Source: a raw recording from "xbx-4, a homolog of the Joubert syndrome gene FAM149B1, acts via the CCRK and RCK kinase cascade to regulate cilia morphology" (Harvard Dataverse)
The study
The authors film GFP-tagged XBX-4, the worm homolog of the Joubert syndrome protein FAM149B1, in sensory cilia of live wild-type worms and dyf-18 mutants (DYF-18 is the worm CCRK kinase).

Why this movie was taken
It is one of many recordings of amphid, phasmid and AWA cilia collected for kymographs and particle velocities. All deposited recordings are included, also those filed as not moving or discarded; which group this one belongs to is not stated. It shows the tail of a dyf-18 mutant, imaged at the phasmid cilia. Grey is XBX-4::GFP, expressed from the xbx-4 promoter (promoter and tag order inferred from the file name); dendrites and tissue autofluorescence may also be visible. Single-plane, one channel (488 nm), 100 frames 0.301 s apart, 0 to 29.8 s, 0.133 µm per pixel (field about 68 µm). No stimulus is recorded; age, immobilisation and orientation are unknown. Light smoothing, fixed contrast, gamma 0.5, no bleach correction; the brightest spots may clip. The stack was probably motion-aligned by the authors, so moving black borders and whole-image jumps or rotations can be artefacts.

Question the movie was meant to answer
Where is XBX-4::GFP in the phasmid cilia of a dyf-18 mutant, and does any of it move along them during the recording?

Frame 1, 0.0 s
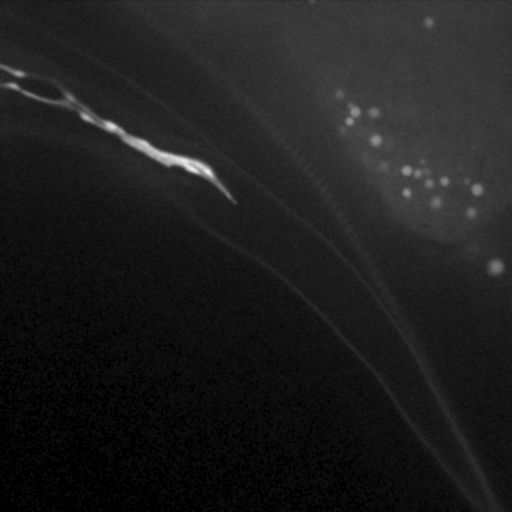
The phasmids are paired sense organs in the worm's tail. In each, the neurons PHA and PHB send dendrites rearward, and each ends in a cilium lying beside its partner in a channel formed by sheath and socket glia. In wild-type worms these cilia are about 8 µm long [PMC11043347]; kinesin-II and OSM-3 carry IFT trains tipward at roughly 0.5 to 1.3 µm/s, and dynein returns them. Other work shows that losing the CCRK-family kinase DYF-18 lengthens cilia [PMC9391949]. This recording asks where XBX-4 sits without DYF-18, and whether it travels like IFT cargo.

XBX-4::GFP is already abundant in the sensory endings. Two processes, probably from PHA and PHB, converge into a bundle that holds most of the signal and tapers to a fine tip toward the tail end. XBX-4 can therefore enter or remain in this region without DYF-18. The strongly labelled stretch runs over 20 µm, too long to be wild-type cilium alone, yet a wild-type tail of the same series is labelled over a similar length. Much of it is therefore probably distal dendrite rather than elongated cilium, with the taper the likeliest ciliary part, though no marker shows the base. Its thickened segments could be local accumulation or overlapping processes. The round granules, probably autofluorescent gut granules, lie beyond a separate, ringed cuticle outline, so they belong to another stretch of body or a neighbouring worm. One frame cannot reveal transport.

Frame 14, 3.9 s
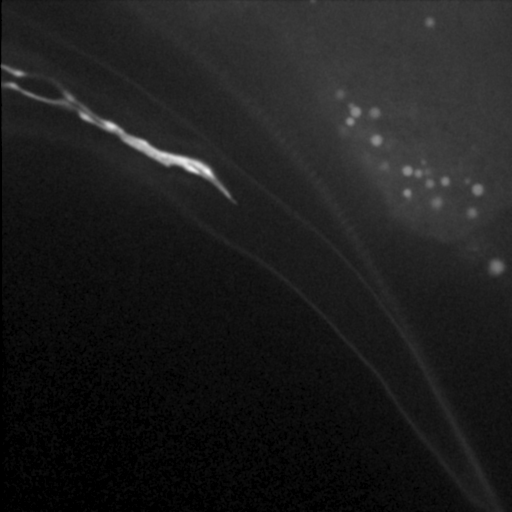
XBX-4 keeps the same distribution along the phasmid endings over these four seconds. The converging processes, the thickened stretches and the tapering tip hold their positions relative to one another, and no distinct particle can be followed along them. At the usual IFT speeds, a train would have covered about 2 to 5 µm, so the prominent swellings are not moving as trains. They are more likely standing pools of XBX-4, or places where the two endings overlap or widen.

This does not show that IFT has stopped in the dyf-18 mutant. A few moving XBX-4 molecules could be lost against such a bright resident pool, especially where two endings lie together, and exchange by diffusion would leave the overall pattern unchanged. The tip neither extends nor retracts detectably, as expected, since cilium length normally changes over much longer times than this.

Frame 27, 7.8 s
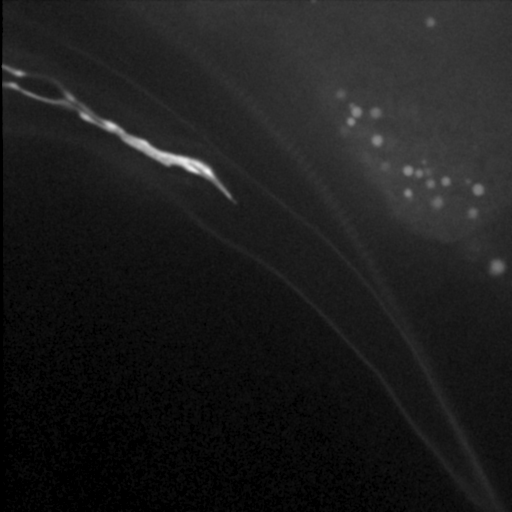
XBX-4 remains a standing population along the phasmid endings, with no visible redistribution for a further four seconds. The two separate processes, the thickened stretches past their convergence and the fine tip keep the same pattern, and no spot advances or returns along them.

The thinner parts are the most informative. Where the two processes still run apart, and in the tapering tip, less resident XBX-4 would hide a passing train, yet none can be followed there either. This slightly strengthens the view that most XBX-4 here is retained or exchanging locally rather than riding in bright, discrete trains. Without DYF-18, XBX-4 might load poorly onto IFT or be held in the ending, but that is a guess: this movie has no IFT marker or wild-type comparison. Faint or closely spaced trains could still escape notice, so absence of transport is not established.

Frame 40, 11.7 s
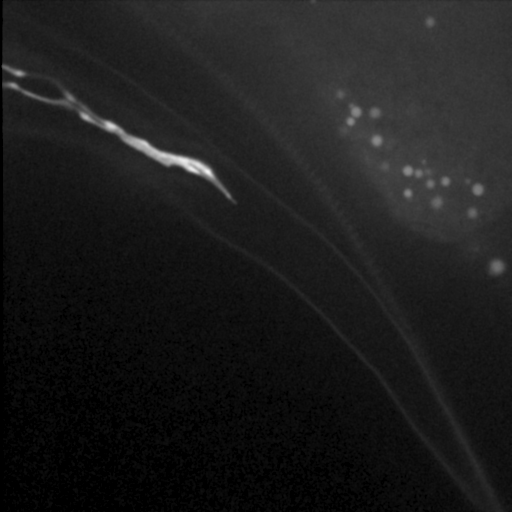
The XBX-4 pools in the phasmid endings still hold their places. The thickened stretches, the two converging processes and the fine tip show no net gain, loss or displacement of XBX-4. Nearly 12 s have now passed, long enough for a train at usual IFT speeds to travel about 6 to 15 µm, roughly a whole wild-type phasmid cilium, yet no discrete particle can be followed.

The lasting unevenness has two likely explanations. Freely diffusing XBX-4 would spread over micrometres in this time, so narrow concentrations would persist only if it is bound or confined. Wider or overlapping endings, however, would look brighter even if XBX-4 were mobile. Just before the taper, the thick stretch still resolves into closely apposed strands, which favours overlap for at least part of it. Only one fine tip is distinct, so the partner may end earlier or lie out of focus. Photobleaching and recovery could separate bound from exchanging XBX-4; this movie cannot.

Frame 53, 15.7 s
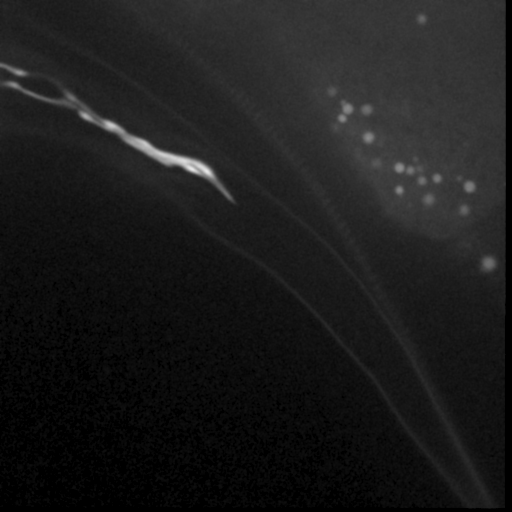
The tail carrying the phasmid endings starts to slide rearward past the neighbouring body, while XBX-4 stays where it was within the endings. The stack is aligned on the endings, so the slide shows up as the gut granules drifting backward by about 1 µm, mostly after 13.8 s. The granules move almost in step with the image border, which means they stayed still and the endings moved, roughly along their own axis toward the tail end. The granules lie beyond a separate ringed cuticle outline, so the slide does not show the dendrites moving past their own gut. The smooth tail outline hides sliding along itself, and over 1 µm I cannot tell whether the whole tail moves or only the tissue around the endings; the whole tail is the simpler reading. A weak muscle contraction or slow relaxation of the mounted worm could drive it, but neither is visible.

This is tissue movement, not transport: the convergence, swellings, apposed strands and fine tip keep their spacing, and no XBX-4 spot travels along them. Surviving this shift, the uneven pattern clearly belongs to the endings themselves. It still cannot separate bound XBX-4 from overlapping or wider endings.

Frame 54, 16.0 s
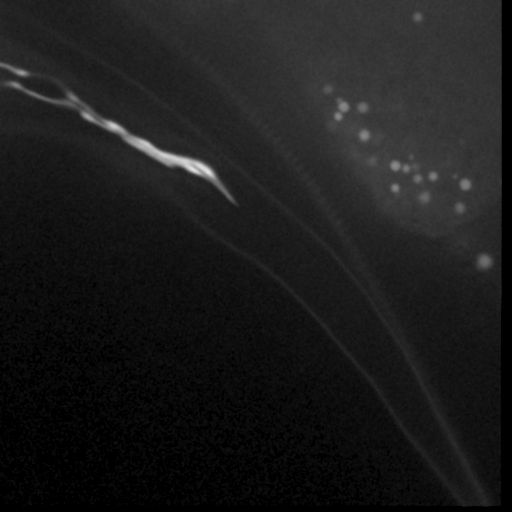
The tail tissue carrying the phasmid endings slides toward the tail end again, now faster: about 0.6 µm in 0.3 s, against roughly 1 µm over the previous few seconds. The granules of the neighbouring body move back almost exactly in step with the image border, so they barely moved and the endings slid past them. This burst, near 2 µm/s, makes slow relaxation of the worm less likely and favours a muscle contraction moving the tail, although no muscle is visible to confirm it.

The endings move as one piece. They turn by only about 0.2 degrees, and the separate processes, convergence, bundle and tip keep their spacing to within about 0.1 µm, so nothing stretches and no cilium grows. XBX-4 keeps its pattern of swellings and apposed strands, with no spot running ahead of them, so the movement carries the endings whole and gives no evidence of IFT.

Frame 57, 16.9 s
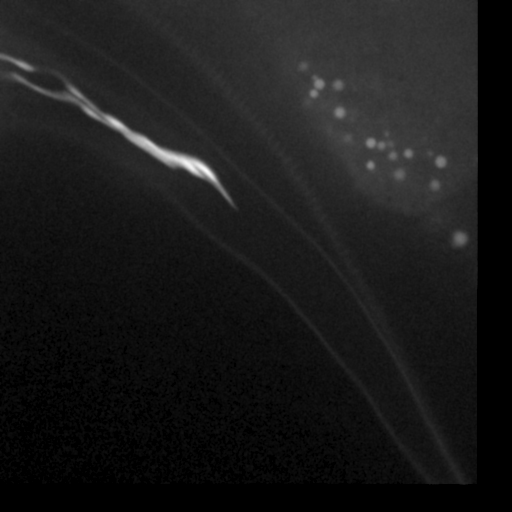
The tail now slides faster still, carrying the phasmid endings toward the tail end by about 4 µm in 0.9 s and speeding up from roughly 4 to 6 µm/s. The granules of the neighbouring body keep pace with the image border, so they stay put and the endings did the moving. Near the field edge, where the tail tapers, its two outlines spread from about 3.9 to 4.8 µm apart: a wider stretch of tail has moved in, so the whole tail is sliding, not just the endings within it. The endings also tilt by about 2 degrees, so the tail is swinging or bending as it slides, probably under body-wall muscle.

XBX-4 keeps its swellings, apposed strands and tapered tip, and the end-to-end length barely changes. The endings brighten by roughly 15 to 20% along both the thin processes and the bundle, while the neighbouring granules do not. A gain everywhere at once during movement is unlikely to be XBX-4 arriving; the tail has probably shifted into better focus. No XBX-4 spot travels along the endings, though motion this fast would make IFT hard to detect.

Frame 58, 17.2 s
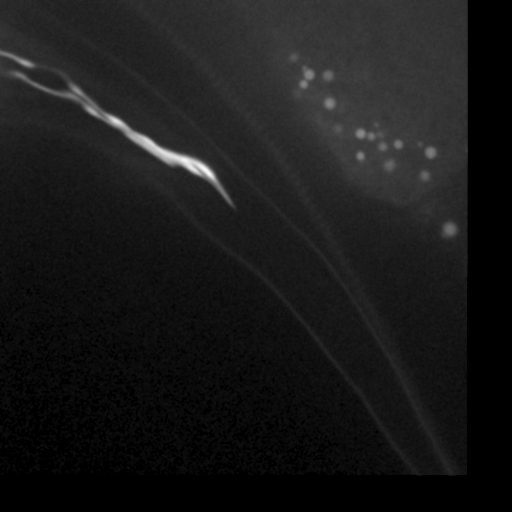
The tail keeps sliding rearward with the phasmid endings, about 1.8 µm in 0.3 s. That is still near 6 µm/s, so the movement is sustained but no longer clearly speeding up. The granules keep their mutual spacing and stay in step with the image border, so the neighbouring body remains essentially still while this tail moves. A freely crawling worm moves at roughly 100 to 200 µm/s, so this is more likely a restrained worm pushing or flexing its tail with body-wall muscle.

The endings also turn by a further 0.8 degrees or so, essentially as one stiff unit. That turn accounts for most of the sideways shift of the separate processes, and what remains is no more than about 0.3 µm, which movement during the exposure could produce. Any bending of the tail therefore lies mostly outside this stretch of dendrite and cilium.

XBX-4 keeps its swellings and apposed strands through the turn, with no separate spot advancing. An IFT train would cover only about 0.15 to 0.4 µm in this interval, less than the tissue displacement, so this step cannot test transport.

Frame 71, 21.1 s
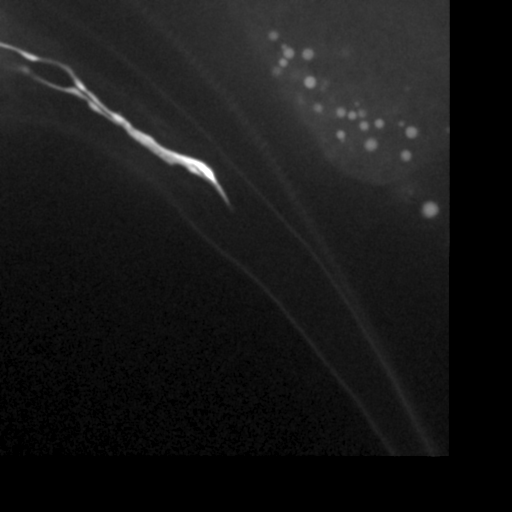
The tail carrying the phasmid endings brakes and comes to rest. Having slid at near 6 µm/s, it drops to about 2 µm/s, covers some 3.5 µm in all, and is almost still by 20 s. It does not spring back, so the worm has probably relaxed or settled into a new restrained posture, rather than giving a twitch with elastic recoil.

The endings turn by another 2 degrees as a unit while the tail brakes. The two separate processes stay about 3 µm apart and keep their distance from the bundle, so the dendrites neither slacken nor get pulled.

At 20.8 s the focal level changes within one frame: gut granules sharpen, the upper process becomes continuous where it looked faint, and its partner dims, while the swelling before the tip brightens and the mid-bundle fades. The faint stretch was therefore partly out of focus, which weakens my earlier claim that the thin parts hold little XBX-4. The brighter places are not evidence of arriving XBX-4, and no particle can be followed along the endings.

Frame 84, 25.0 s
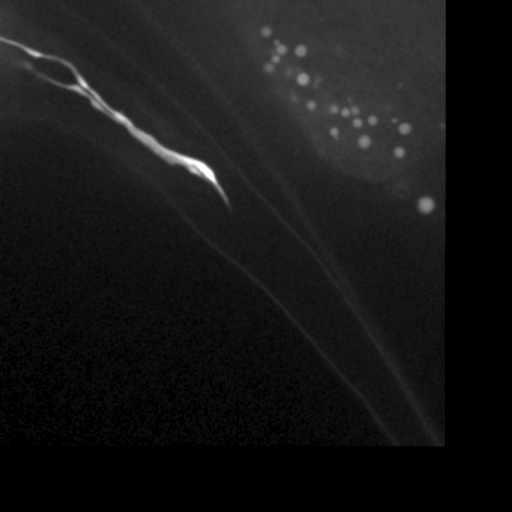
The tail shifts briefly in depth and returns, and the phasmid endings keep their XBX-4 throughout. By 23.8 s the middle of the bundle has dimmed to less than half and blurred while the swelling before the tip stays bright and the upper process brightens, and a different set of granules comes into focus. By 25.0 s the earlier strands and most of the brightness are back. Loss and reloading of XBX-4 would be unlikely to restore the same pattern so quickly, so the dip is probably defocus, from a tail roll or a change in focus. It also implies that the mid-bundle lies at a different depth from the swelling.

While the bundle is blurred, a faint loop appears beside it, probably a membrane or cell outline at another depth, perhaps glial; its identity is unknown.

Just before the dip, between about 21.7 and 22.9 s, the endings slide rearward by a further 1.3 µm while the granules again stay behind. During the depth change the granules shift by almost 1 µm themselves, more than the endings do then, so the neighbouring body moves or rolls too and may help push the tail out of focus. No XBX-4 particle can be followed, though the focus change would hide faint ones.

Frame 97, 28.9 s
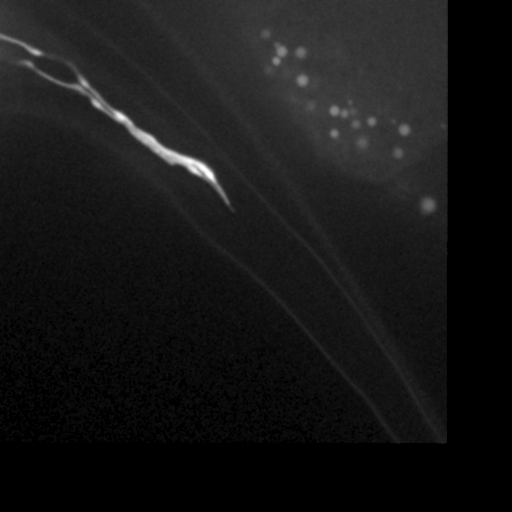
The two phasmid endings swap prominence because the tail has probably tilted or shifted in depth again, not because XBX-4 has passed from one to the other. Mostly between 25 and 26.5 s, the lower process sharpens while the upper one fades just before the convergence. Some gut granules blur at the same time, and the pattern then holds. This reverses the change at 20.8 s and supports the view that the two processes lie at different depths.

Each process again shows a small XBX-4 concentration before the convergence, as both did before the tail moved. The lower one has come back into focus at its old place, so it is a lasting swelling or pool, not a train. Both lie more than 30 µm from the tip, far more than the roughly 8 µm of a wild-type phasmid cilium [PMC11043347], so they are more likely swellings of the dendrites than ciliary bases, although no marker settles it. The swelling before the taper resolves more clearly into two strands, again favouring overlapping endings. The taper regains about 0.5 µm and returns to its earlier length, from better focus rather than growth.

After almost 29 s, XBX-4 clearly occupies the endings without DYF-18, but no directed movement can be followed. Faint or masked transport remains possible.

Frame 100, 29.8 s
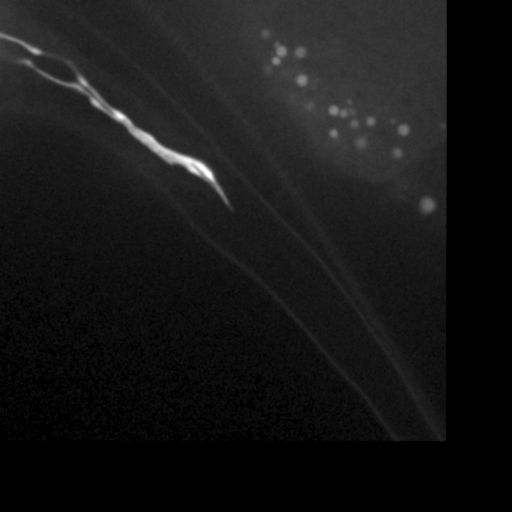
XBX-4 stays in place along the phasmid endings over this last second, and the tail is nearly at rest, with drift of only a few tenths of a micrometre. An IFT train at usual speeds would move about 0.3 to 1.2 µm, yet the small concentrations on the two separate processes keep their distance from the convergence. That favours local pools or swellings over trains, though the interval is short. The tip's slight apparent lengthening does not continue, as expected if focus rather than growth caused it.

The swelling before the taper keeps a narrow, weakly labelled gap between its bright strands. I read this as two overlapping endings, but a single ending that bends back or is locally widened would also fit.

Over the whole movie, XBX-4 reaches and persists in these endings without DYF-18, and the clear movements were of tissue. Directed XBX-4 transport was not seen, but bright resident protein, focus changes and tail motion leave weak transport possible.

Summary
The phasmid neurons PHA and PHB probably supply the paired processes that converge into the brightly labelled bundle. In wild-type cilia, IFT motors carry proteins outward and back. Here, XBX-4 fills endings that lack DYF-18, in an uneven pattern ending in a fine tip. From 0 to about 13.8 s that pattern holds, with its total signal steady to within a few percent and no particle travelling along it.

From about 14 to 20 s the whole tail slides rearward by roughly 11 µm past a neighbouring stretch of body, peaking near 6 µm/s, and then stops without springing back. Body-wall muscle in a restrained worm probably drives this, though no muscle is visible. A second slide of about 1.3 µm follows near 22 s. The endings turn by about 8 degrees between the first and last frames as a nearly rigid unit, and their length from convergence to tip stays near 26 µm. They brighten by about a quarter between 16 and 18 s, while the neighbouring granules do not, and from 20.8 to about 26.5 s depth changes make strands fade and return. By 29.8 s XBX-4 has its original distribution, so the visible changes were tissue movement and focus rather than redistribution of the protein.

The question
The movie answers this partly. It clearly shows XBX-4 without DYF-18 in the converging processes, the thick bundle and the fine tip (0.0, 11.7 and 29.8 s). No ciliary base is marked. Wild-type phasmid cilia are about 8 µm long [PMC11043347], and a wild-type tail of the same series is strongly labelled over more than 20 µm too, so much of the bundle is probably distal dendrite and the tapered end, 5 to 6 µm long here, the likeliest cilium. I found no directed movement of XBX-4 in the quiet period from 0 to 13.8 s, which is the best test: regular trains as bright as about 5% of the local signal would have been detected in the taper, and fainter ones in the bundle. In that wild-type tail, faint XBX-4 tracks run both ways in the taper, at about 0.6 µm/s tipward and 1 µm/s back, and none were found in the thick stretch. They are weak and do not stand out in every part of that recording, so one short mutant movie cannot show that DYF-18 is needed for the movement. Weaker or rarer trains are not excluded, and the slide and focus shifts after 14 s cannot test transport well.

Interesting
1. Each separate process has an XBX-4 concentration about 7 µm before the convergence, visible at 0.0 s and, at the same spacing, at 29.8 s. They lie more than 30 µm from the tip, and a wild-type tail of the series has similar spots far forward of its tip, so dendritic swellings are likelier than ciliary bases. I am confident they persist and moderately sure of that reading. A transition-zone marker such as MKS-5 would decide.

2. The swelling before the taper contains separate strands around a weakly labelled gap, and only one tip is distinct. Another dyf-18 tail of the series has a similar swelling with a gap at the same place. It could be where the endings overlap or widen near the ciliary bases. I have low confidence in choosing. Labelling one neuron, or electron microscopy, would tell.

3. At the field edge the tail outlines spread from about 3.6 to 5.3 µm apart as the endings slide, while the granules stay nearly still behind a separate, ringed cuticle outline. A wider stretch of a tapering tail has moved in, so the whole tail slid and the granules belong to another body region or worm. I am fairly sure of the slide but cannot say whose body it passes. Wider-field brightfield imaging would show.

